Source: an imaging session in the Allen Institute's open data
# Fast and slow somatostatin cells in one patch of mouse visual cortex

The largest signal in this patch of primary visual cortex came from an inhibitory neuron that pictures seemed to switch off. Flashes pushed its activity down. Yet when either of two particular pictures kept flashing and the mouse was aroused and moving, the cell could ignite and stay on for many seconds, surging in the blank gaps between flashes. A second cell produced long bursts mainly for the pictures that its neighbours ignored. A third climbed slowly as one picture repeated.

The other eight cells did something more familiar: they answered each flash with a brief pulse. All eleven carried the genetic label for somatostatin (Sst) interneurons. In this mouse the label covered two tempos of calcium activity, one that follows each glimpse and one that rises and falls over several seconds. The slow patterns are each a single cell, so they show what such a neuron can do and say little about how common it is.

## The circuit and the experiment

Other work has established the wiring. Sst cells are excited by nearby pyramidal neurons and inhibit pyramidal dendrites in return. The excitatory synapses they receive facilitate, growing stronger during a train of spikes, so their inhibition tends to arrive late (Stachniak et al., 2023, PMC10601374). They also inhibit, and are inhibited by, the interneurons that make vasoactive intestinal peptide, or VIP (Millman et al., 2020, PMC7591255). Experience shifts this circuit: Sst cells respond more to a grating that has become familiar over days (Hayden et al., 2021, PMC8287992).

Here a five-month-old male mouse, water-restricted and head-fixed on a running disc, was imaged 275 micrometres below the cortical surface, probably in deep layer 2/3, with the calcium indicator GCaMP6f. A natural picture flashed for a quarter of a second every three quarters of a second, in a series typically twelve flashes long. Licking when the picture changed earned water. About 4% of flashes were omitted. The eight pictures, numbered 1 to 8 here, were fairly new: the mouse had trained on another set and had seen these in three earlier sessions. Five minutes of grey screen came before and after the hour-long task, followed by ten showings of a 30-second film.

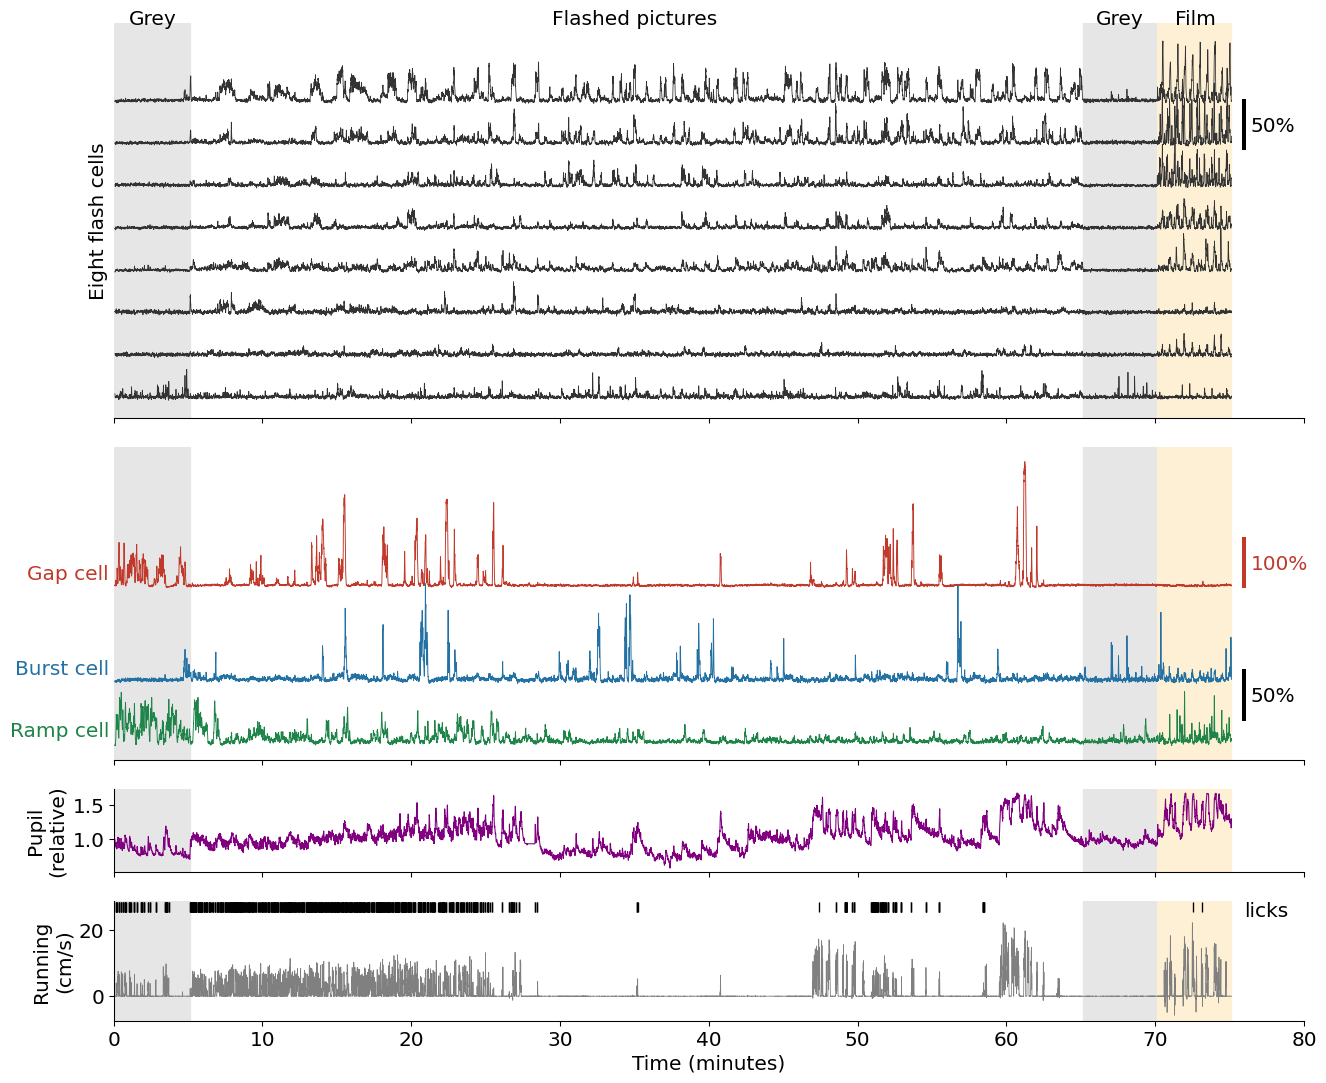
The traces show the eight "flash cells" and the three slow cells, which I call the gap, burst and ramp cells. The mouse worked for about 22 minutes and then largely stopped. In that early stretch it caught 28 of 53 changes but also licked at 30% of similarly timed repeats, so it was impulsive, though better than chance. Afterwards it caught 4 of 212. Most of this session therefore describes cortex that is seeing pictures without acting on them.

Signals are percentages of a cell's resting brightness, after removing the glow of the surrounding mesh of fibres, the neuropil. A bright background makes them underestimates. A little screen light reached the detector, and it confirmed the stimulus timing to within one imaging frame, 32 milliseconds. The tissue crept about 18 micrometres sideways during the session, and probably in depth too, since some cells' resting brightness above their surround halved while others' more than doubled.

## One cell is recruited by the pictures that interrupt it

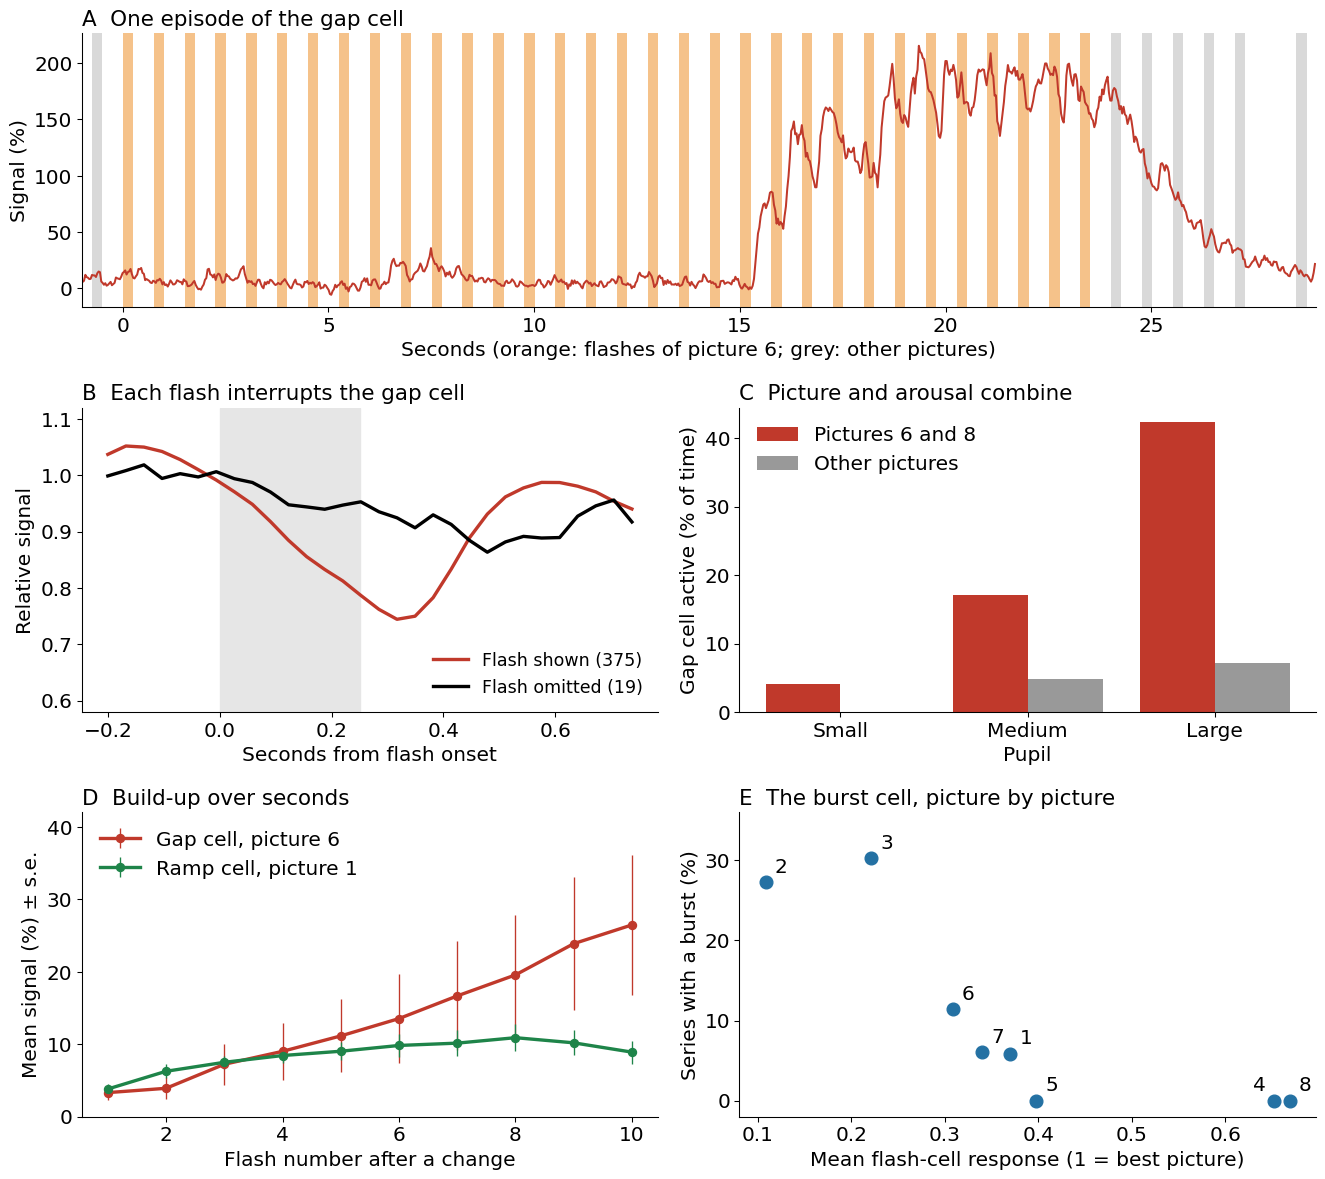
The gap cell had 39 episodes during the task, counted as more than a second spent at least 20% above rest, ignoring brief dips. They lasted a median of 6 seconds and up to 31. The largest reached 268%, whereas no flash cell exceeded 51% during the task. Thirty-one episodes began during pictures 6 or 8, which filled only 28% of the hour (p < 0.001 against time-shifted picture sequences).

Recruitment was slow and uncertain. Over the first ten flashes of picture 6, about seven seconds, the average signal rose from 3% to 26% (panel D). That smooth average hides a more abrupt process. The cell ignited in only 15 of 35 series of that picture, and in the example in panel A it waited 15 seconds.

Once it was active, a flash cut its signal by about 25% on average. The trough came roughly 0.35 seconds after onset, and the signal had recovered by 0.6 seconds (panel B). This could have been a simple response to the picture turning off, in which case the signal should drain away when a flash is omitted. Instead it held up, falling only 7% by the time of the usual trough (19 omissions; p = 0.03 against real flashes). The cell appears to fire continuously and be interrupted, though a rebound after its favoured pictures may add to each surge. A change of picture tended to break the episode: the signal fell as usual but then stayed down, at 65% of its starting level compared with 97% after a repeat.

The mouse's state mattered as much as the picture (panel C). During pictures 6 and 8 the cell was active 4%, 17% and 42% of the time when the pupil was small, medium and large. During other pictures the figures were 0%, 5% and 7%. Movement accounted for much of this, since in a still mouse the first three values shrank to 0%, 1% and 13%. Some 85% of episodes began within a second of movement, compared with 34% of all moments in the task.

Arousal was neither sufficient nor always necessary, however. The cell was essentially silent throughout the film, when the pupil was wider than in any other block, and busy on the opening grey screen, when the pupil was small. Artefacts are unlikely, because during episodes its flash-locked swing was about 30 times that of the adjacent neuropil, and its correlation with brain motion was at most 0.11.

My guess is that this cell receives two visual inputs, a fast inhibition from flash-driven interneurons and a slowly accumulating, picture-selective excitation, with movement and arousal bringing it near threshold. A continuous film would leave no gaps in the inhibition. The pattern partly resembles that of VIP cells, which are suppressed by familiar pictures and ramp up between them in this task (Garrett et al., 2020, PMC7043888). But VIP cells ramp further during an omission, and this cell did not. Its molecular identity is unverified, although the known strays in this mouse line, 6% to 10% of labelled cells, are fast-spiking parvalbumin interneurons rather than VIP cells (Hu et al., 2013, PMC3857604).

## A second cell bursts for the pictures its neighbours ignore

The burst cell had 25 episodes, lasting a median of 3.3 seconds and reaching 119%. Its preferences were almost exactly the reverse of those of the flash cells (panel E). Pictures 2 and 3 were the weakest stimuli for that group, evoking on average 11% and 22% of each cell's best response. They brought a burst in 19 of 66 series. The three pictures that drove the flash cells best brought a burst in none of 103. Across the eight pictures, the rank correlation between burst probability and flash-cell response was −0.95.

Unlike the gap cell, the burst cell was indifferent to running. It was active about 3% of the time whether the mouse moved or sat still. Nearly half of it overlapped a flash cell in the image, and the two signals leaked into each other. That leak made them more alike, so it cannot readily explain opposite preferences, and the correlation was unchanged with the overlapping neighbour left out.

One possible mechanism is competition. Pictures that strongly engage the local circuit may recruit enough inhibition to veto the bursts, while weak pictures let them through. Bursts did not need a picture at all, since five, mostly brief, occurred in the ten minutes of grey screen. Flashes may prolong them, however. During a burst the signal fell 40% across an omission and 11% across a flash, although this rests on 12 omissions. With only eight pictures, and a pattern noticed after the fact, the cell could also simply prefer features that its neighbours do not.

## A third cell builds up slowly, and fades over the hour

The ramp cell preferred picture 1. Its signal climbed from 4% on the first flash to 11% on the eighth, about five seconds later (panel D), while each flash added a ripple of about two percentage points. The signal also drained slowly, with a time constant of about 1.2 seconds after the picture changed, against roughly 0.35 seconds for a flash cell's pulse. Its calcium level thus reflected the recent past more than the present flash.

This response weakened from 23% in the first ten minutes of the task, which held just two series of that picture, to 4% in the last ten. Much of the fall came soon after the mouse stopped working. The cell had not died or left the focal plane, because the film afterwards drove it to 31% at the same moment on repeated showings. But its resting brightness above the surround dimmed by about 40%, so drift probably explains part of the loss. Habituation and waning motivation are candidates for the rest, and they cannot be separated here because both advanced with time.

Other work finds that some Sst cells in visual cortex grow more active during a sustained stimulus while others decline (Heintz et al., 2022, PMC8873261). The ramp and gap cells may belong to the first kind, although much of the ramp cell's climb could be slowly cleared calcium piling up, without any growth in firing.

## The flash cells are selective

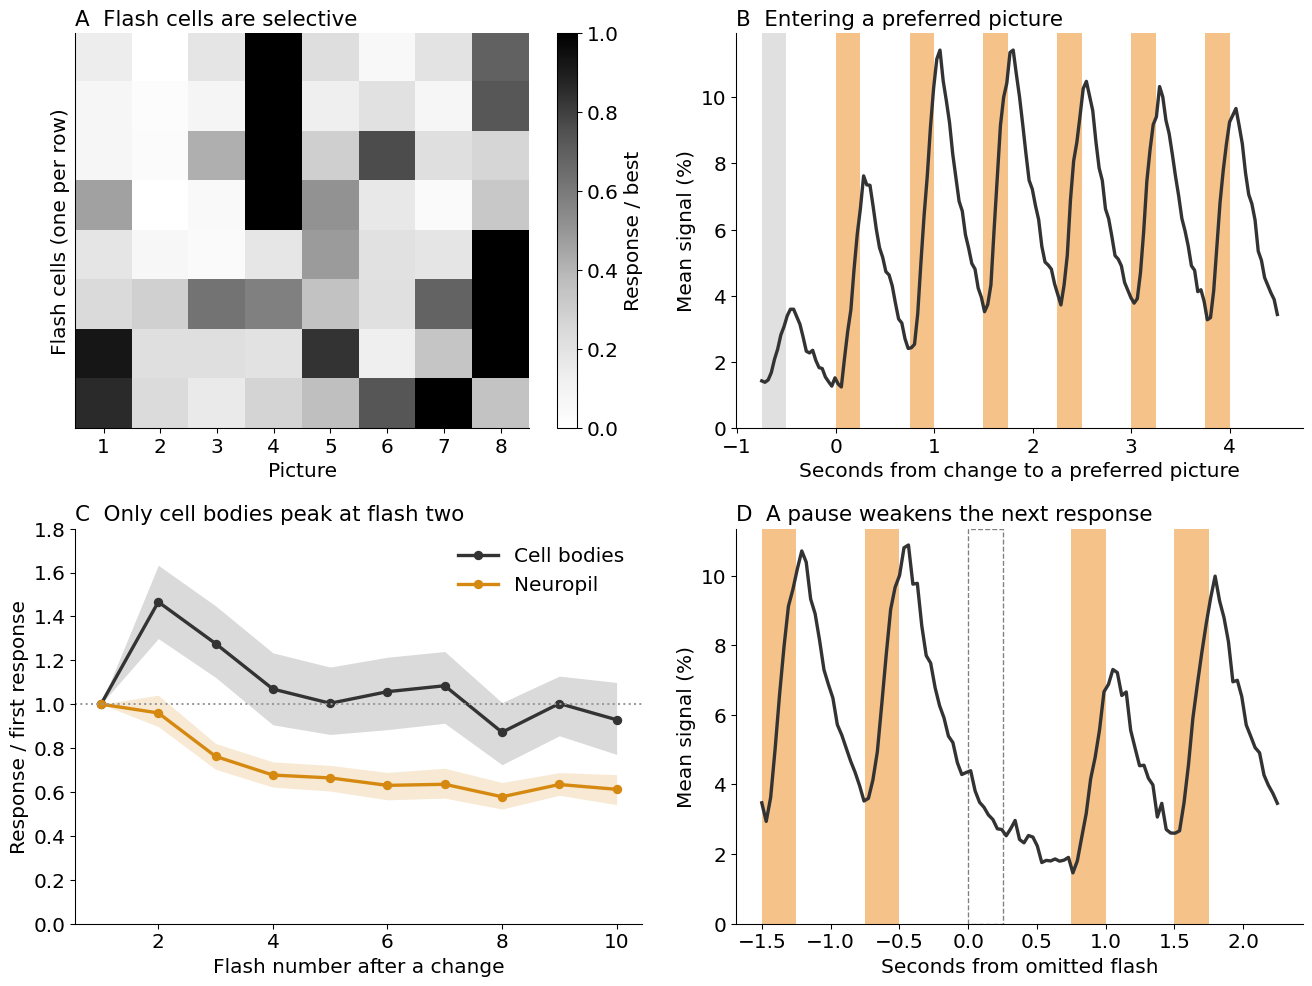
The eight flash cells reached half their response 0.11 to 0.20 seconds after a picture appeared and peaked at about 0.3 seconds. Their best pictures raised the signal by 2% to 15% per flash. They were far from indiscriminate (panel A). The best picture evoked a median of 3.9 times the average response to the others, measured on series not used to choose it. Preferences were very similar in the two halves of the task, with correlations of 0.89 or more.

Seven of the eight preferred picture 4 or picture 8, so the inhibition this group supplies probably varies a good deal from scene to scene. Their other preferences differed, and the average tuning correlation between two cells was only 0.24. Their responses to a single flash were enough to identify the picture 45% of the time in held-out data, against 13% by chance. The likely explanation is that each cell pools a partly different set of pyramidal neurons. Differences in receptive-field position could produce this without any special wiring.

## The second flash counts for more than the first

A simple change detector would respond most to the first flash of a new picture. The flash cells responded most to the second (panels B and C). For their preferred pictures, the second rise was 1.47 times the first (95% interval 1.29 to 1.65). Seven cells went this way and one went the other, at 0.81. Licking and running were not responsible, since the ratio was 1.45 in a still mouse that was not licking. Adaptation then set in for all eight cells, and by flashes eight to twelve the response was 38% below its peak.

A pause undid the boost (panel D). Ordinary adaptation predicts a larger response after the rest provided by an omitted flash. Instead the next response fell to 77% of the one before the omission (interval 67% to 89%), and it recovered one flash later. Whatever primes these cells fades appreciably when the interval between flashes stretches from 0.75 to 1.5 seconds. The priming may not require the same picture. In six of the seven cells that allowed the comparison, the first response tended to be larger if the outgoing picture had also excited the cell.

Facilitating synapses or a lingering depolarisation could do this, and would let a new picture pass with relatively little Sst inhibition for one flash. But one observation argues for caution. The neuropil, presumably made of many Sst cells' axons and dendrites, showed neither effect. Its second response was 0.96 times its first, and its response after an omission was 1.07 times the one before. Calcium indicators are nonlinear (Wei et al., 2020, PMC7518847), so calcium left in a cell body from one flash could make the next look larger. The later adaptation appeared in both cell bodies and neuropil and is the firmer result. The priming is clear in cell-body calcium but needs confirming with spikes.

## Running has its own effect on each cell

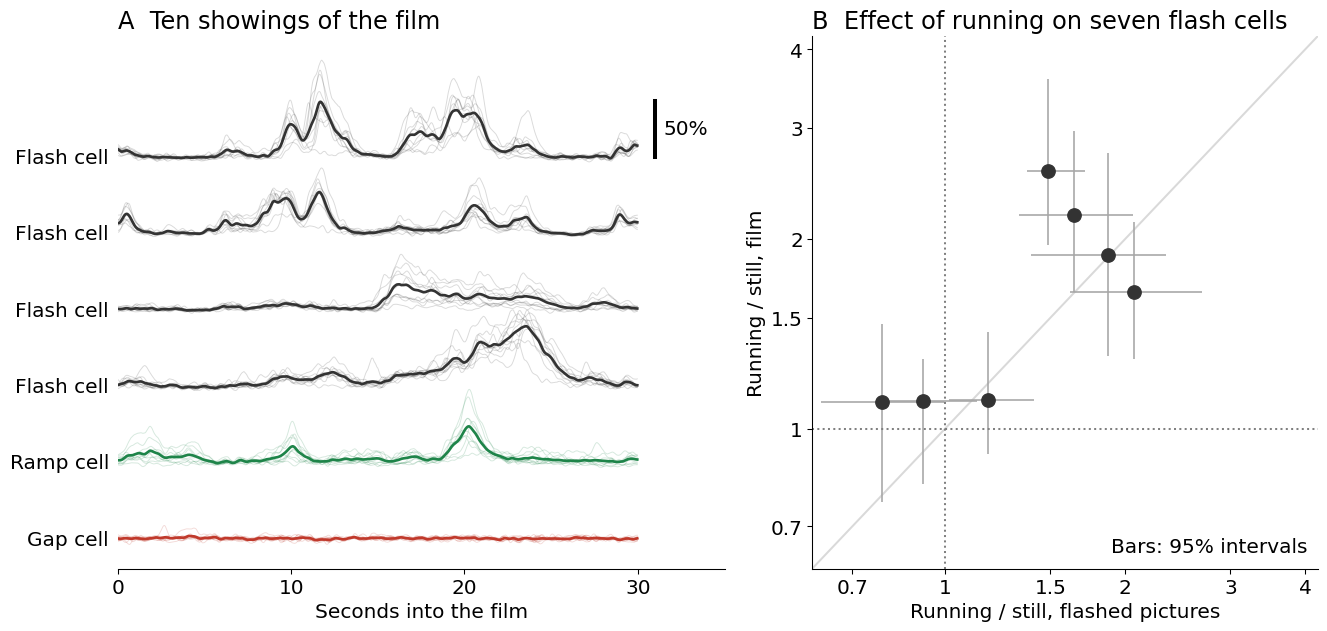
The film drove all eight flash cells and the ramp cell at repeatable moments, with correlations of 0.61 to 0.99 between alternate showings (panel A shows examples). The flash cells' peaks were a median of 2.5 times those for their best picture. Continuous stimulation and higher arousal may both have contributed. The film also gave an independent test of how running affects each cell.

During the task the mouse ran in slow bouts, typically at 5 centimetres per second. Running multiplied the responses of four flash cells by 1.5 to 2.1. Three changed little, with ratios of 0.8 to 1.2. The eighth dropped to 0.32 of its response in a still mouse. During the film, comparing the same scenes with and without running, the first seven sorted themselves in the same way (panel B). The same four were multiplied by 1.7 to 2.6 and the same three by about 1.1. The suppressed cell could not be reliably retested, because it answered just one scene, during which the mouse seldom ran. For the other seven, the effect of running carried across two quite different stimuli.

In the task, the four increases and the one decrease kept their direction after allowing for pupil size, gaze, licking, brain motion and time in the session. Two of the three little-changed cells then showed gains as well, so that middle group is the least secure.

Elsewhere, running has been found to increase Sst responses during visual stimulation, contrary to the simple scheme in which running excites VIP cells and these silence Sst cells (Pakan et al., 2016, PMC5030095; Dipoppa et al., 2018, PMC5946730). Both outcomes occurred side by side here. Plausibly, extra pyramidal excitation wins in most cells and VIP inhibition wins in the exception. Molecular subtypes of interneuron also differ in their dependence on brain state (Bugeon et al., 2022, PMC9279161).

Giving up the task had no common effect on the flash cells. Their early responses were 0.6 to 1.6 times their later ones, with a median of 0.9, and drift may account for some of that spread. They identified the picture about equally well in both periods, and their response to a change did not differ detectably between hits and misses (p = 0.44).

## On a grey screen, different cells are active

Without pictures, seven of the eight flash cells were nearly silent, spending no more than 0.5% of the time above a 10% signal. The exception, active 2% to 5% of the time, was the cell that running suppressed. When the flashes stopped, the group subsided with no rebound.

The flash cells' second-by-second correlation averaged 0.23 during the task and 0.32 during the film, but only 0.03 and −0.01 in the two grey periods. That reflects how little signal was left: on the final grey screen, six of the eight fluctuated no more than the measurement noise. Sparse or steady firing, coordinated or not, could have gone unseen.

Two slow cells dominated instead. Before the task, the gap cell was above the 10% level for 58% of the time and the ramp cell for 68%, compared with 12% and 9% during the task. On the same grey screen after the task, the figures were 0% and 4%. Dimming may exaggerate the ramp cell's decline, but the gap cell had grown brighter and produced its largest episode four minutes before the task ended. Pupil size does not explain the difference either, since the pupil was smaller in the first grey period, when the cell was active.

The mouse did behave differently. It licked 68 times and sometimes ran before the task, and did neither on the grey screen afterwards. I would guess that these two cells receive an input related to thirst or expectation that pupil size fails to capture, though settling after the start of the experiment would look much the same. In either case, what Sst cells do "at rest" depended on which cell was watched and when. A blank screen left most of them with almost no visible activity, while two others were active for most of the wait before the first picture.

